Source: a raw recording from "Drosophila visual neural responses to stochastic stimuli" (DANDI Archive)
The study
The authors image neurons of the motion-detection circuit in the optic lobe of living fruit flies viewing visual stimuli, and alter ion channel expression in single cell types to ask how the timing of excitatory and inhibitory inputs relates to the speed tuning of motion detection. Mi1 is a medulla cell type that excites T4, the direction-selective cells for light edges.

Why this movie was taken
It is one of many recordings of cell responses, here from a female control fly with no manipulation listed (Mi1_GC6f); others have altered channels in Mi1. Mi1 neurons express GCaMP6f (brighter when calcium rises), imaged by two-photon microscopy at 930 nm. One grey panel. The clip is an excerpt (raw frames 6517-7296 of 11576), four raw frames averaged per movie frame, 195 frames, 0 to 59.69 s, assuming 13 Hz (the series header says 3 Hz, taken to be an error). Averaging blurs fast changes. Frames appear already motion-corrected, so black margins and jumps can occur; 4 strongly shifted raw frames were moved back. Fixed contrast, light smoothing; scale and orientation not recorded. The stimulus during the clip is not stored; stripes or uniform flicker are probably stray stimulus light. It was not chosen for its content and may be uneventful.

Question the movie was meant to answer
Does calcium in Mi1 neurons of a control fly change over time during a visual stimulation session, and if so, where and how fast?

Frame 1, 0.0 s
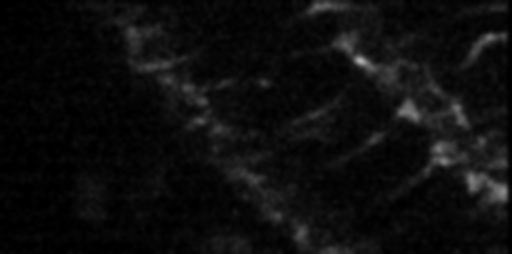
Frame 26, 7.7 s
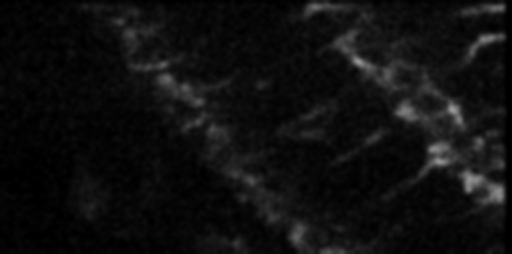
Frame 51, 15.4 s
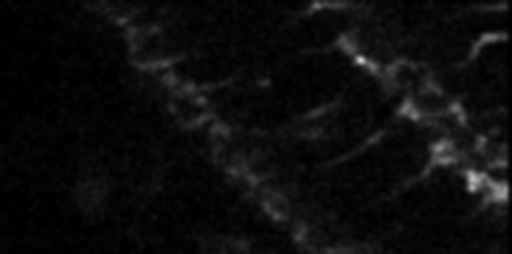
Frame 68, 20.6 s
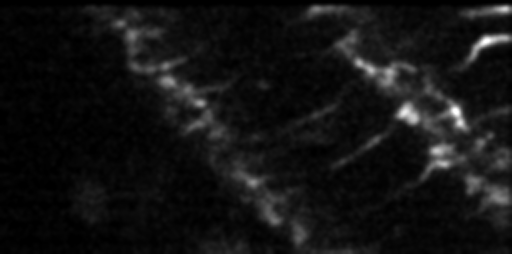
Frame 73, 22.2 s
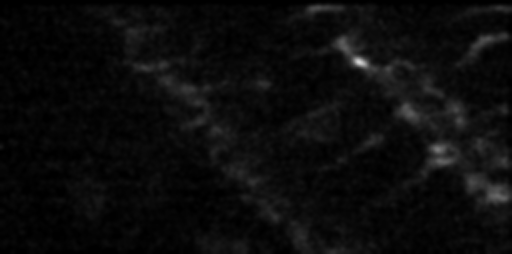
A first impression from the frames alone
The inner swelling of the edge arbor brightens alone, unlike the whole-arbor events. Seen: at 8.3 s and again at 15.1 s the inner swelling is much brighter than its outer partner, and the third lobe stays dim. At 3.4 and 35.7 s all three brighten together, and at 24.9 s the outer swelling is at least as bright as the inner one. The outline at 15.1 s resembles that at 15.4 s, when the inner swelling is already dimmer. Inference: there may be two classes of event, a local varicosity transient and a whole-arbor transient. Either calcium is compartmentalised inside one Mi1 arbor (local channels or local synaptic input), or two neighbouring cells overlap here. Compartmentalised calcium would mean one Mi1 cell does not send a single signal from all its terminals.

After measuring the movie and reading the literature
Two fly-neuron swellings brighten together, rarely apart
Two touching bright swellings in a fly's visual brain rose together in all 17 counted events, one being relatively brighter early in the clip and outlasting the other once, for a cause (focus, local calcium or overlapping cells) that this recording cannot settle.

Tests that came out against the claim or could not be run come first. The inner swelling (A) does not brighten alone: in 17 of 17 unclipped events it and its outer partner (B) rise together. The test that would decide between one cell and two, sparse labelling with a reference dye, cannot be run, nor can raw 13 Hz frames be examined.

What is seen is narrower. At 8.3 s A rises 139%, B 42% and the third lobe C 48%. At 14.8 s all three rise, and at 15.1 s A is still at +194% (clipped, so a lower limit) while B and C have fallen to +34% and +19%. Compared with the later movie these frames are 4.3 to 7.5 SD off. Compared with their own first 18 s, the 8.3 s and 14.8 s frames are within 1.8 z and only 15.1 s stands out, at 3.6. So the 8.3 s event reflects a slow rise of A relative to B early in the clip (median ratio 0.85, later 0.63-0.66), and 1 of 17 events shows a real-looking divergence, lasting one averaged frame. There are no two classes: A's normalised rise is over 1.5 times B's in 8 of 17 events and below it in 3 of 17.

The early excess lies between two motion excursions, and A's quiet level is raised then. Focus or tilt at the field edge is a plausible cause, but whole-field measures predict only 14% of the residual and epoch images look alike. Focus explains 15.1 s poorly: little shift, still remote spots, and change confined to A.

On cell identity the evidence conflicts. In shifted planes the visible neurite enters B and A is a separate lump, suggesting two cells. But after removing the common layer signal A and B correlate 0.80, against -0.30 to 0.31 among other columns, suggesting one arbor, subject to blur. The neurite partial correlation that I had relied on fails its control, as another column's neurite behaves the same. I therefore lowered the two-cell reading to 30% and put a shared arbor with a slow brightness change first at 45%; local calcium is about 20%.

Processing could matter: averaging four raw frames blurs timing and movement, clipping truncates A, motion correction cannot restore axial shifts, and the arbor is cut by the field edge; the excerpt gives only five early events. The nearest opened paper (PMC10616905) showed divergent sibling boutons in Kenyon cells with sparse labels. The source paper could not be opened. All claims concern this one edge arbor in one fly.

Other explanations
Two overlapping Mi1 processes: about 30% (lowered from 60%). For: in shifted planes the resolved neurite enters B and A is a separate dim lump; A-dominated NMF component. Against: private A-B correlation 0.80 against near zero for other columns; A-B spacing about 26 px, shorter than 41-48 px between other neighbours (inferred from positions). My partial-correlation argument failed its control: B's neurite follows B not A (0.64, -0.12), but the neurite of column D does the same (0.64, -0.53), so it does not assign A to another cell. Dimness of A in shifted planes may be focus.
Local calcium in one Mi1 branch: about 20%. For: shared signal suggests one arbor, and at 15.1 s A alone stays high. Against: a single averaged frame in 1 of 17 events; 0 of 17 A-only events; clipped A; no cell identity.
Noise, clipping or display alone: about 5%. Clipping hides A's excess. The one-frame result has no replicate.

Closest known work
Nearest: PMC10616905 (passages opened): sibling boutons on one sparsely labelled Kenyon cell axon show divergent calcium plasticity. Same: swellings of one fly neuron need not behave alike. Differs: learning-induced, another cell type, cell identity secured by sparse labelling.
PMC8371135 (passages opened): CT1 terminals respond in a spatially confined way, said to be consistent with strong compartmentalisation (Meier and Borst 2019, not opened). CT1 is an amacrine cell, not Mi1.
PMC6079023 (passages opened): Mi1 calcium in one ROI over layers 8-10; averages across arbors.
PMC5435463 (passages opened): EM of T4 inputs including Mi1; context, no calcium.
Left as new: at most one one-frame divergence between lobes of unproven identity.

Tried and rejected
Neurite partial correlation as evidence for two cells: withdrawn, since another column's neurite gives the same pattern. Two discrete event classes: not supported, raw A:B rise ratios run 0.66, 0.69, 1.04, 1.34, 1.68, 1.95, with 8.9 only on the 15.1 s decay. My earlier statement that A and B are probably neighbouring columns seeing nearly the same stimulus: withdrawn, other columns do not share their private signal. Saturation as cause: rejected. Bulk in-plane motion: rejected for frames 28-29 and 49-50. Whole-field focus as complete cause: 14% cross-validated variance only; quiet-image correlations between epochs 0.970-0.977 (split-half 0.951) show no gross plane change, which counts against focus, but a local tilt at the edge is untested. Cross-movie pair counts do not discriminate. The first registration script failed and was rerun.

